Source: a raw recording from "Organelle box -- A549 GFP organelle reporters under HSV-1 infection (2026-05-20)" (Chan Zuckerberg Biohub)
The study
Live A549 human lung adenocarcinoma cells, each well carrying one GFP-tagged organelle marker, were filmed uninfected or with mCherry-tagged herpes simplex virus 1 (HSV-1) at MOI 3, to collect organelle images over the course of infection. For this marker there are 9 uninfected fields (well D3) and 16 infected fields (well C3).

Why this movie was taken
It is one uninfected control field from well D3, not chosen for what it shows. Top left: GFP-tagged COG8, a Golgi apparatus marker, as a maximum projection that may not span the cells' whole depth. Top right: label-free phase reconstructed from brightfield, one plane. Bottom left: the viral mCherry channel, one plane; no virus was added to this well. Bottom right: Hoechst (DNA), one plane. Spinning-disk confocal, 0.349 µm per pixel. There are 8 frames, 3 h apart, at 0 to 21 h after virus was added to the infected wells; cells can move, divide or detach unseen between frames. Fluorescence is reduced in size and shown at fixed contrast with gamma 0.7; the brightest parts can saturate. Bleaching, drift and focus are uncorrected. Fields of one well may overlap and are not independent replicates.

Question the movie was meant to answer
Without virus, do the COG8-marked Golgi, the nuclei and the cell layer change over 21 h, and if so how?

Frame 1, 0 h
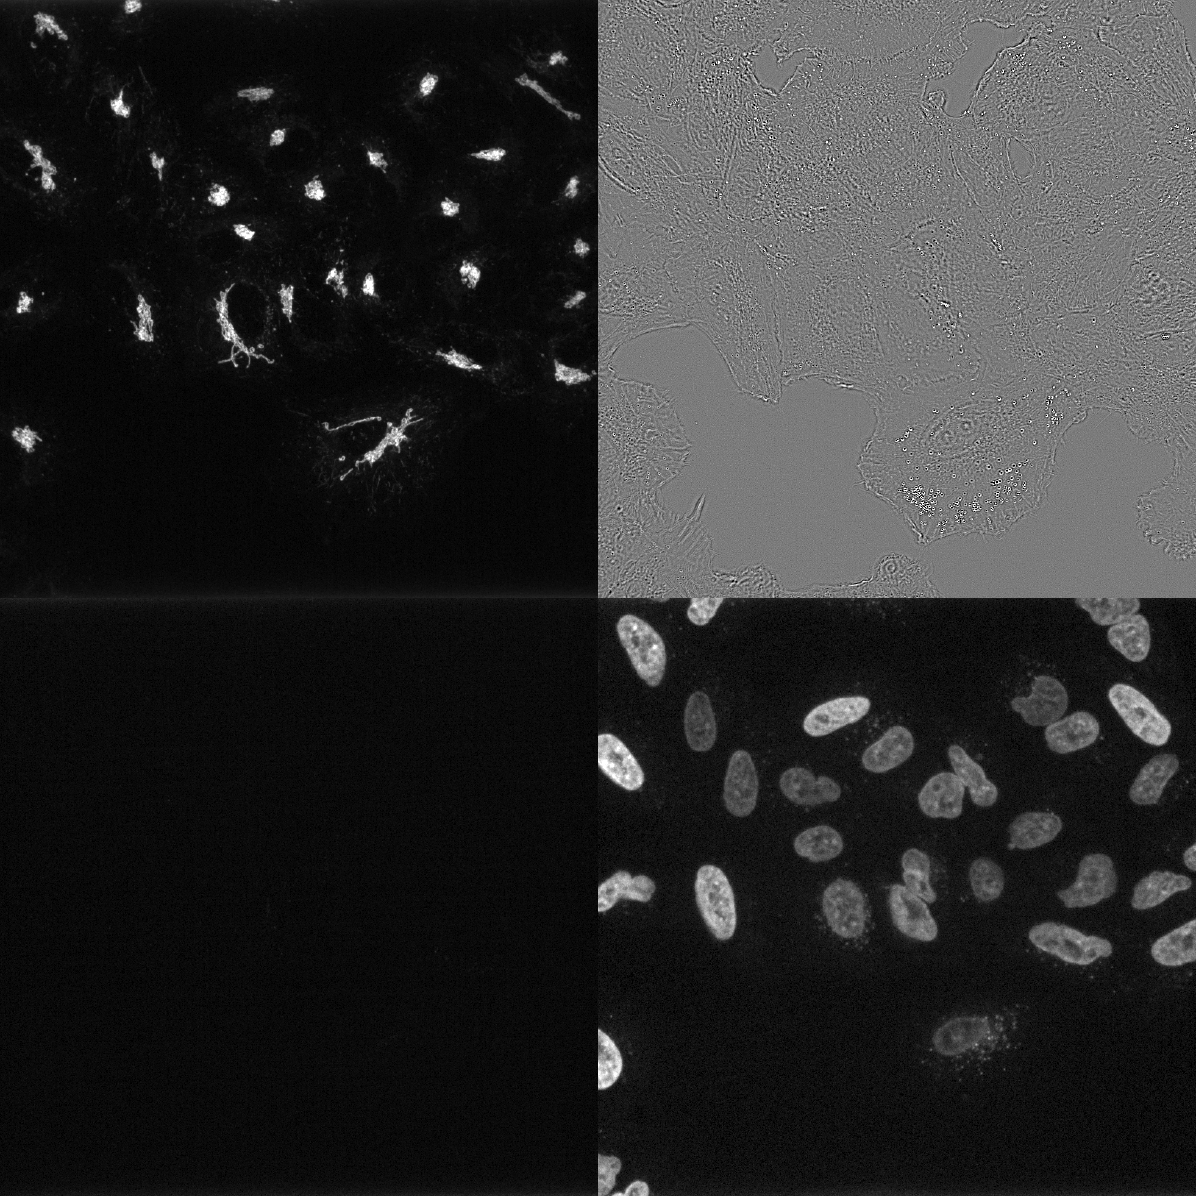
These A549 cells, a lung adenocarcinoma epithelial line, form a spreading sheet in which each cell sorts and glycosylates its secretory cargo in a Golgi ribbon. COG8 is a subunit of the COG complex, known to tether vesicles that recycle enzymes between Golgi cisternae; microtubules normally gather the stacks beside the nucleus, near the centrosome. This uninfected field asks how much Golgi, nuclei and sheet change on their own over 21 h, the baseline for judging HSV-1 effects.

At the start the Golgi is largely intact: most cells hold COG8 in one compact juxtanuclear mass, with little dispersed signal. Its form varies, though. One ribbon curves along a nucleus and ends in tubules, and a large, spread cell at the sheet's free margin has long Golgi branches and many phase-dense granules. Its nucleus stains weakly for DNA, with Hoechst puncta on the Golgi side, possibly dye trapped in lysosomes, though mitochondrial DNA is an alternative.

Nuclei are in interphase, with no clear mitotic figures; several are lobed or indented, as is common in cancer lines. The sheet has two small gaps within it and leaves a broad stretch of open substrate at its margin; cells have yet to cover almost a fifth of the field, which is room to spread or migrate. No viral mCherry is evident, as expected.

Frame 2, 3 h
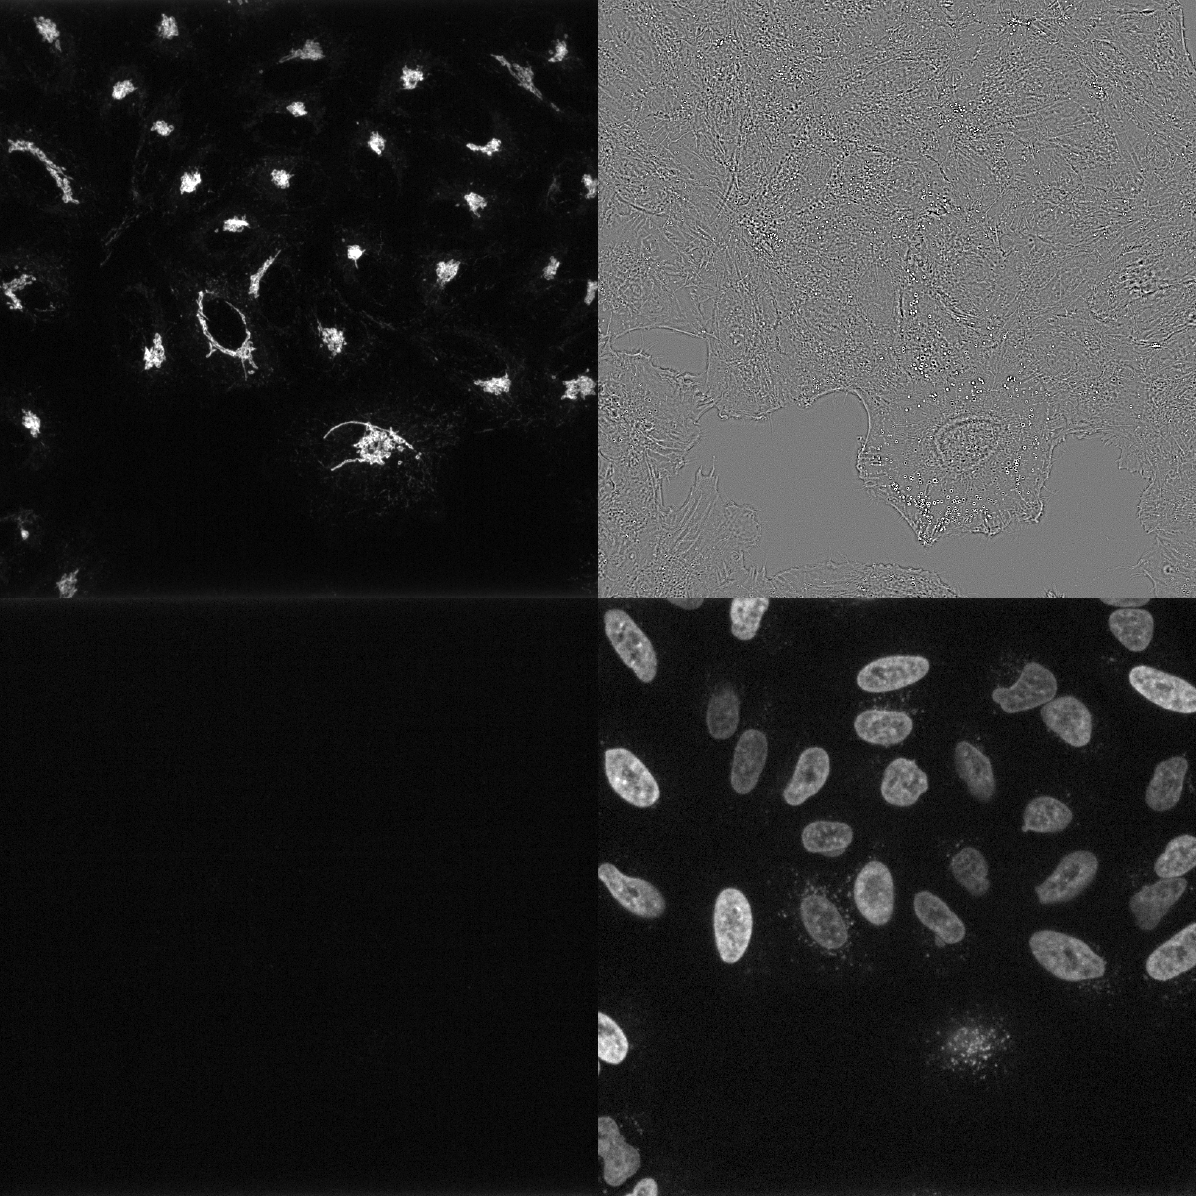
The sheet is closing its gaps by spreading and crawling while its Golgi ribbons stay whole but change shape. Cells have sealed the two small gaps higher in the sheet, and a neighbour at the left has met the margin, reducing the space between them to an enclosed pocket; the larger opening persists. Nuclei shift and some overlapping pairs separate, as expected of motile cells. No mitotic figure is visible, so movement and spreading can account for the closure.

Most cells keep a compact juxtanuclear COG8 mass. The curved ribbon has extended to nearly encircle its nucleus, while the large marginal cell has gathered its branches into a mass with two curved arms. That mass now overlies the nucleus, which phase still shows, and Hoechst puncta lie over it too. Golgi and puncta have probably moved together around the centrosome, which would favour lysosomes over mitochondrial DNA, though nuclear rotation or a different focal plane could contribute. Such ribbon remodelling therefore occurs without virus, and mCherry remains absent.

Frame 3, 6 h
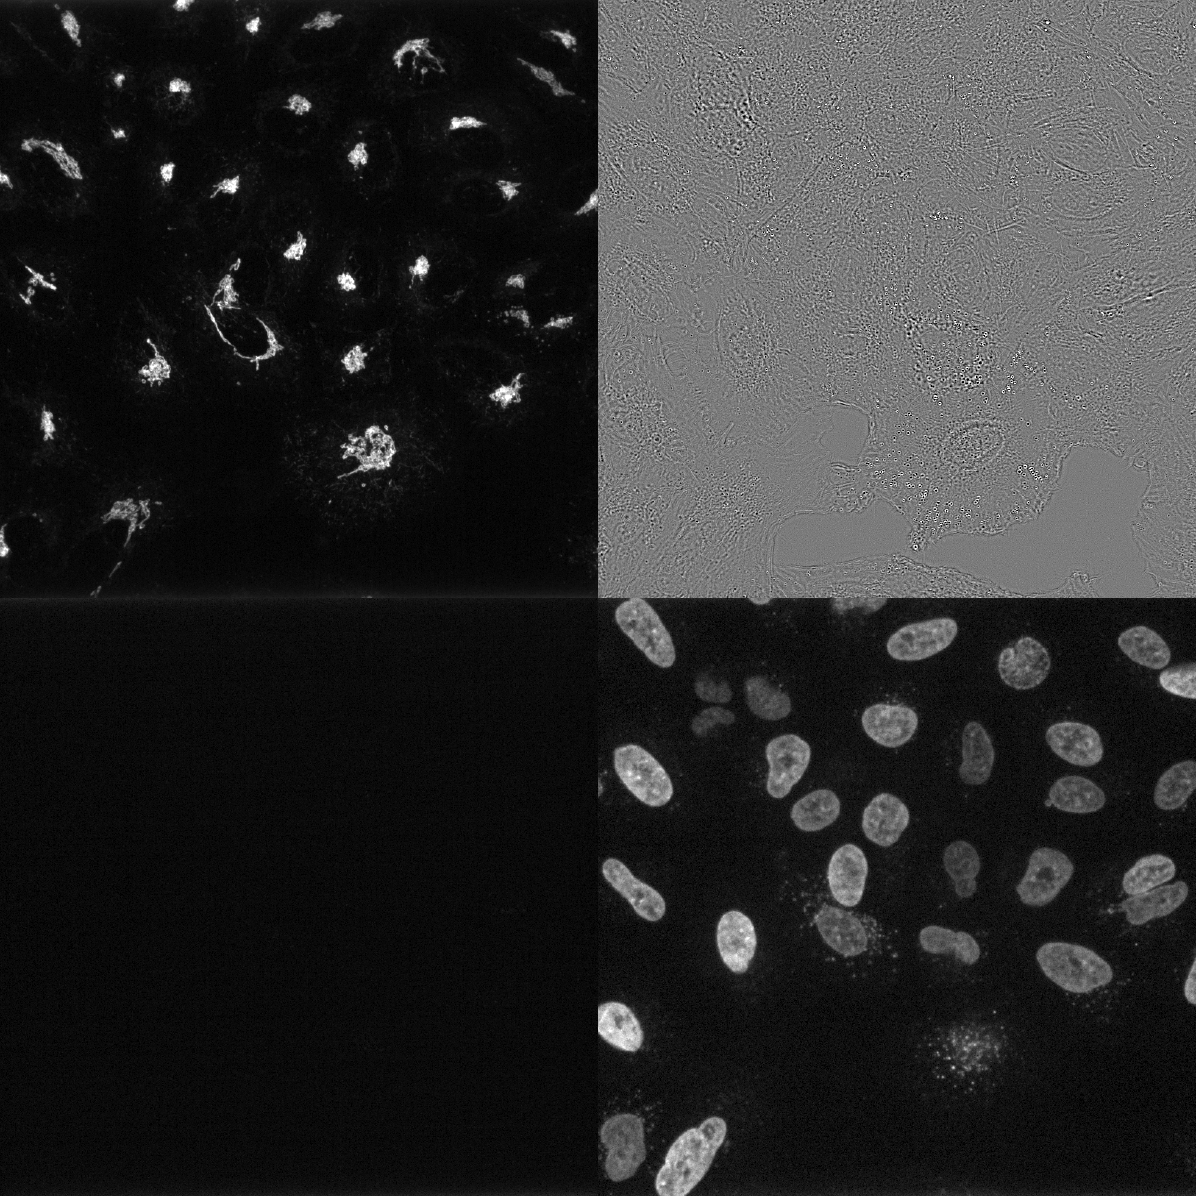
The sheet keeps closing, and one cell has probably divided. Two small, faint nuclei now face each other where a larger nucleus lay, each with a tiny COG8 mass on its outer side. Their curved, concave outer faces also suit late telophase or early G1, when daughter Golgi reassemble beside the separated centrosomes. Mitosis itself fell between frames, so a lobed nucleus or neighbours moving together is less likely but possible. Division can now add to crowding, though spreading still explains most closure: cells have filled the left pocket, while the marginal cell and its neighbour below nearly bridge the larger opening.

Interphase Golgi keep remodelling. The near-ring has reopened into an arc, and the marginal cell has drawn most of its arms into a lacy perinuclear mass, with faint COG8 puncta around it. Near the top, a branched ribbon caps a rounded, coarsely textured nucleus, possibly early prophase but not clearly condensed. mCherry remains absent.

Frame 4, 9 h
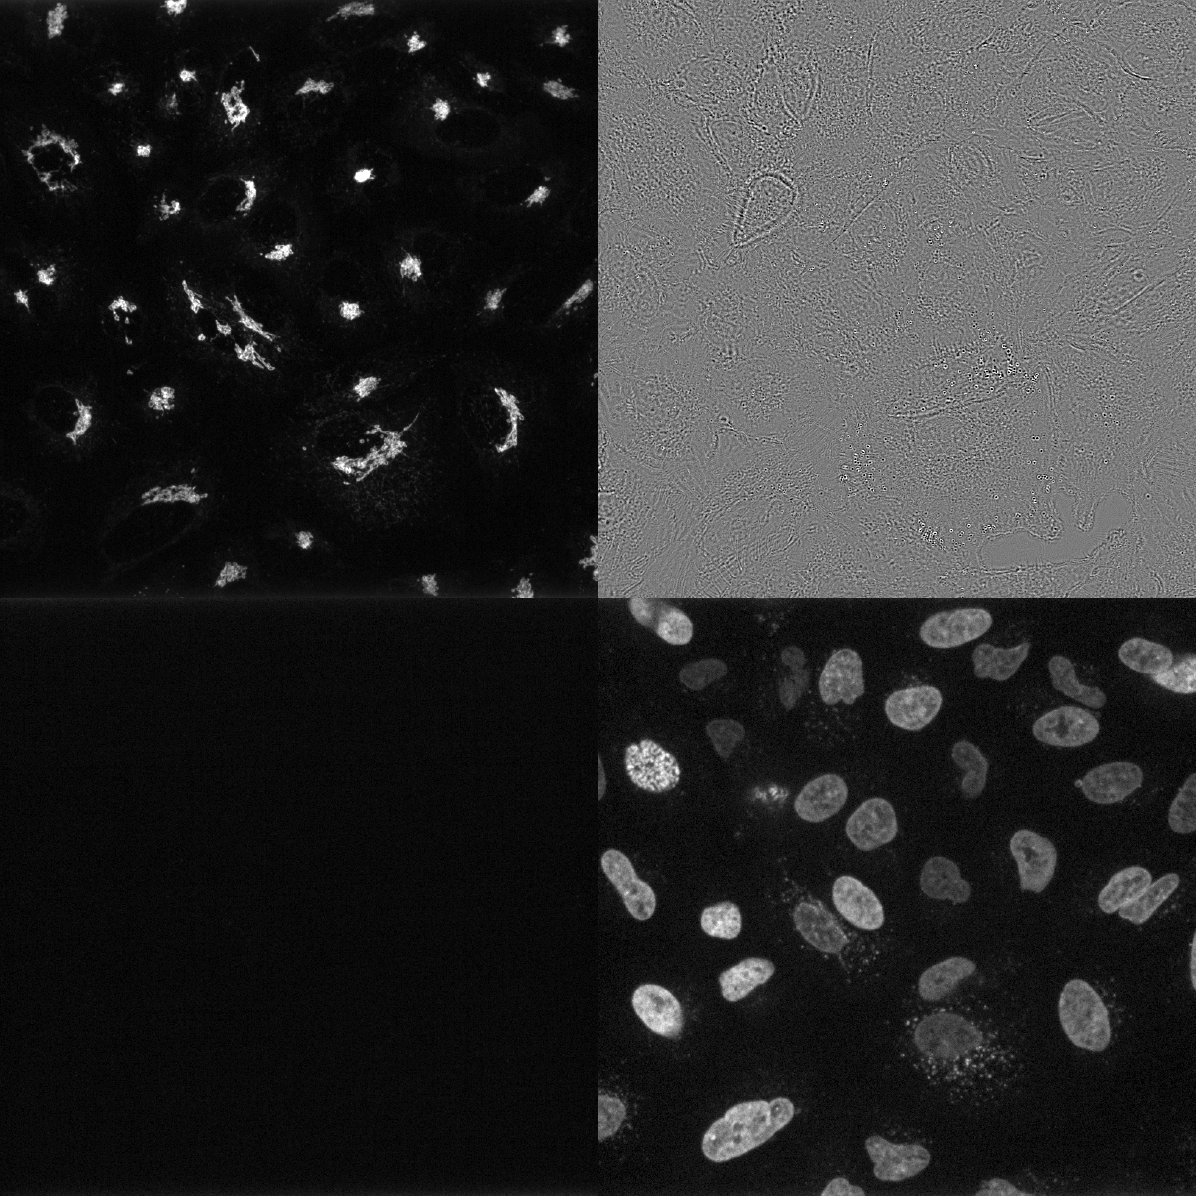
The sheet is now proliferating as well as spreading. One cell on the left has reached prophase: its Hoechst-stained chromatin is condensed into coarse threads, and its formerly elongated COG8 ribbon is a broken ring of pieces around the nucleus. Mitotic entry is known to unlink the ribbon (PMC9263219), so this is Golgi dispersal without virus.

Two smaller, bright nuclei have replaced a single bright one, each with COG8 on its outward side, so that cell very probably divided. The suspected early-prophase cell near the top has probably divided too, leaving two neighbouring nuclei with compact Golgi, and the earlier presumed daughters have moved apart. Another cell has rounded up, with only patchy Hoechst in plane; it may be mitotic or detaching.

The marginal cell's ribbon now curves along one side of its nucleus, where Hoechst puncta are densest, supporting their shared movement. The arc in the cell above now looks split into strands without visible chromatin condensation, but the cell overlaps a brighter neighbour, and the strand hugging that neighbour's nucleus is probably the neighbour's own Golgi. Only a small opening remains, about 1% of the field, and mCherry is absent.

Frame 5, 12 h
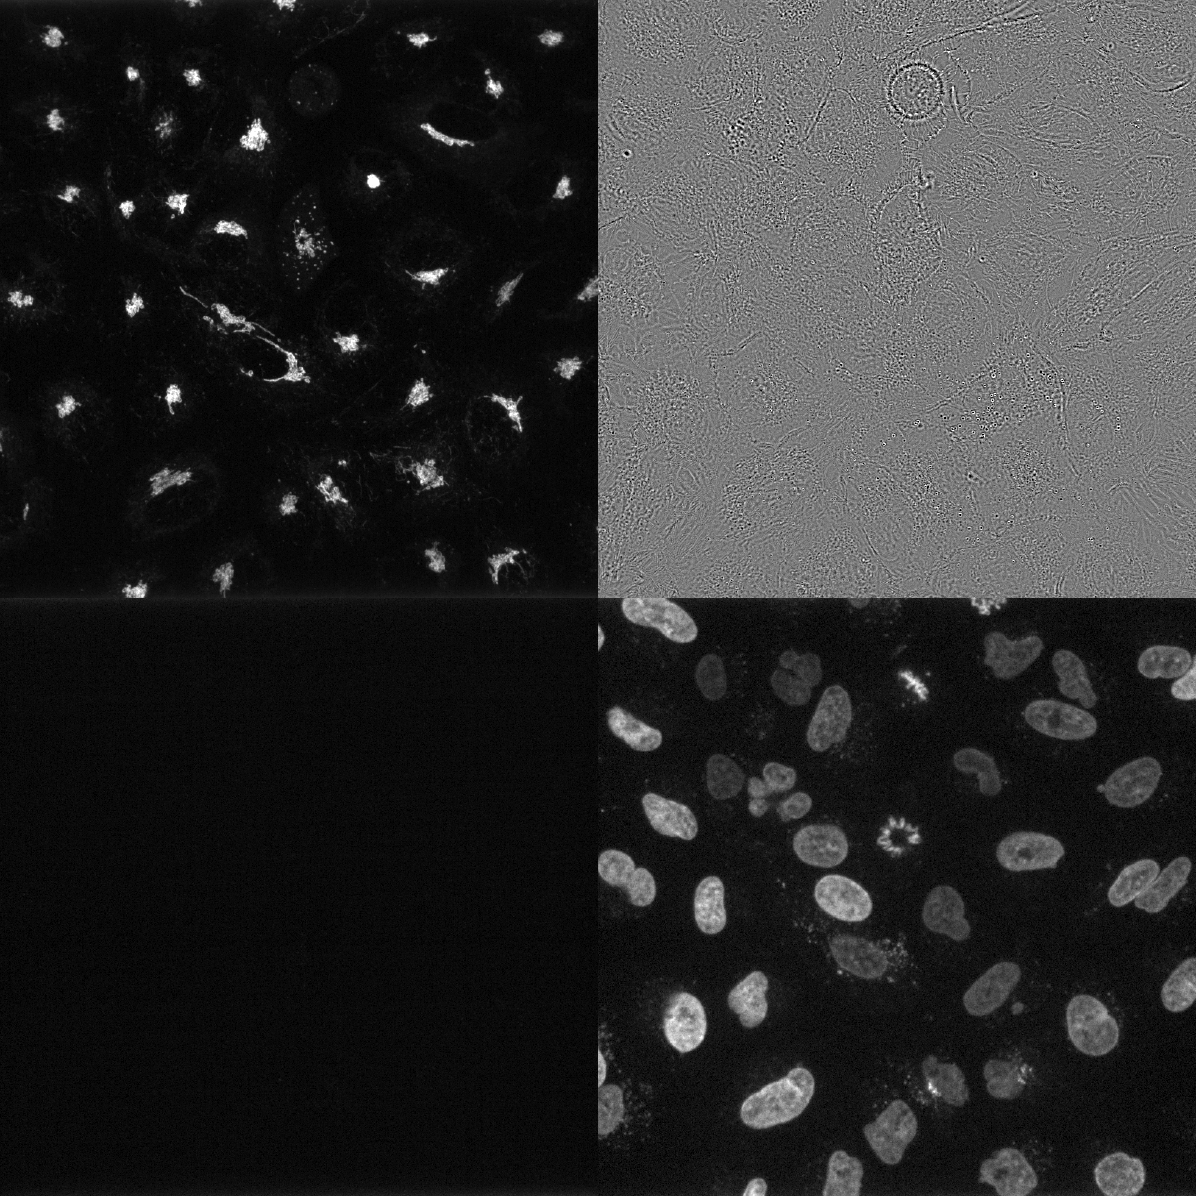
The sheet has closed while cells keep dividing, so mitosis is now the main reason Golgi disperse. Cells have filled the last opening. In a rounded metaphase cell near the top, chromosomes align on a plate and COG8 is mostly diffuse haze. A cell below it, in prometaphase with a chromosome ring, keeps COG8 as scattered puncta around a central cluster. Both probably had compact Golgi at 9 h. The known loss of stacks in mitosis explains this without virus. A third set of condensed chromosomes is cut by the field's upper edge. One small loose COG8 patch at the upper left has no nucleus in the Hoechst plane, so its cell's phase is unknown.

The dispersal appears reversible: two nuclei with compact Golgi probably replace the prophase cell. The large marginal cell has probably divided too; its two likely daughters carry COG8 and Hoechst puncta on their outer sides, further supporting lysosomes gathered near centrosomes.

The rounded cell at 9 h was probably mitotic, not detaching: several small nuclei now cluster around COG8 there, suggesting missegregation or mitotic slippage. Elsewhere, the split strands now form a long, thin ribbon running past two overlapping cells, so how much of it belongs to the cell that had the arc is uncertain. mCherry remains absent.

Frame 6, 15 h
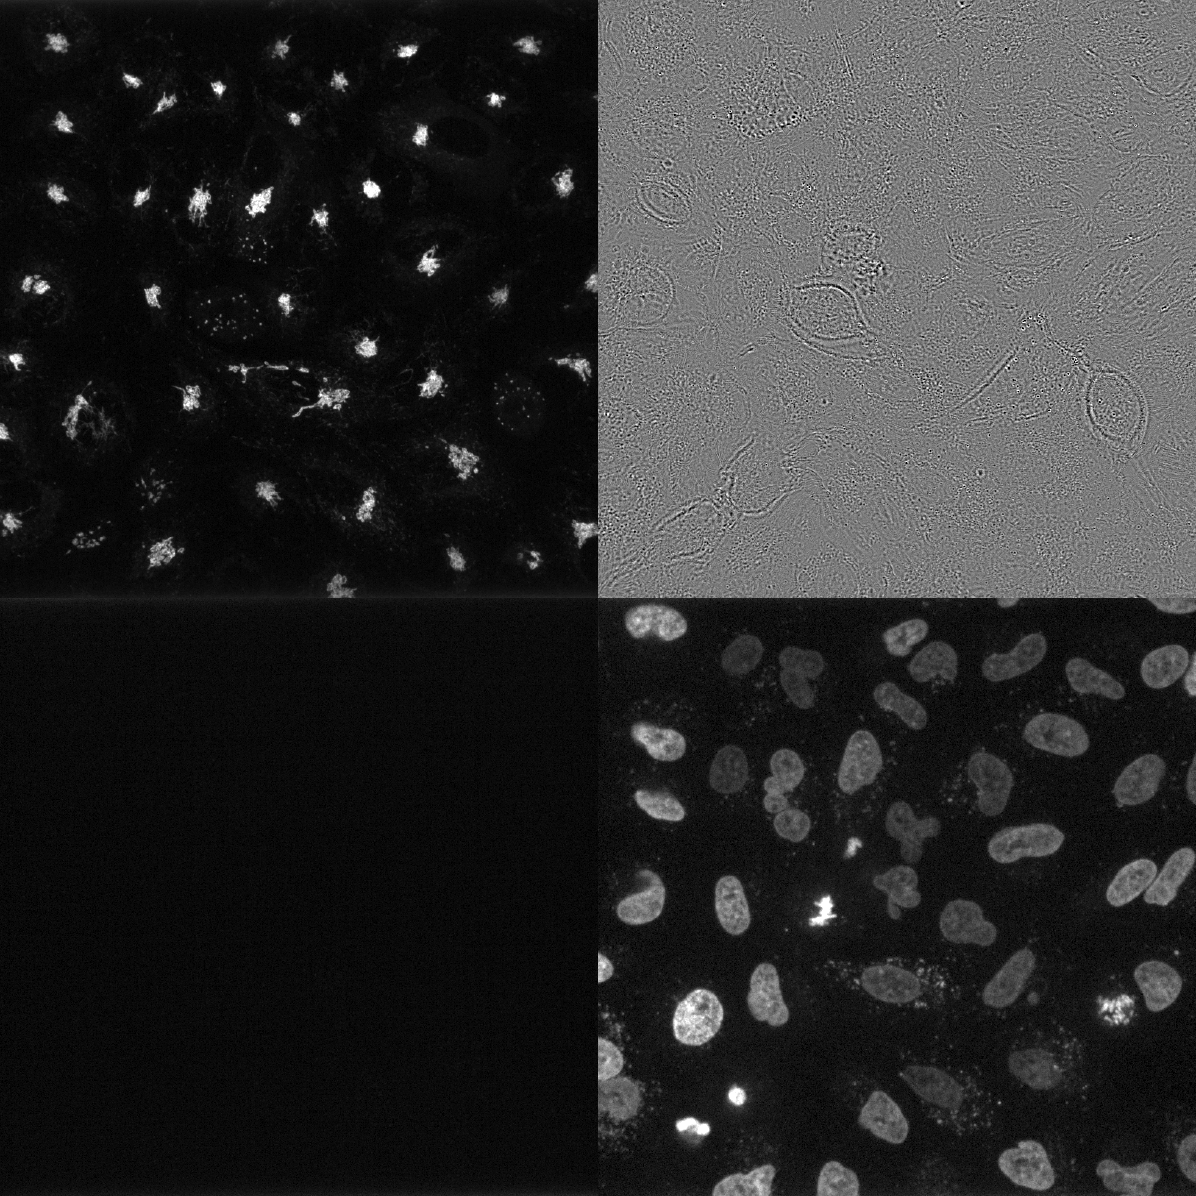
The closed sheet is still dividing, and this frame catches both Golgi dispersal and recovery. At the lower left, a lobed nucleus has given way to two compact chromatin masses in late anaphase or telophase, each with COG8 puncta clustered on its outer side. This is the most direct support yet for the earlier inference that Golgi regather near separated spindle poles.

Two rounded cells, one with irregularly aligned chromosomes and one in prometaphase, have lost their ribbons and carry scattered puncta. A blebby neighbour with a small, dense Hoechst mass could be mitotic or dying. A coarsely textured bright nucleus with loosened COG8 may be entering prophase.

The metaphase and prometaphase cells seen at 12 h have probably divided into cells with compact Golgi, so recovery can take under 3 h. The latter's likely daughters have strongly lobed nuclei, and the multinucleate cell persists with COG8 alongside, suggesting imperfect segregation is tolerated so far. mCherry remains absent.

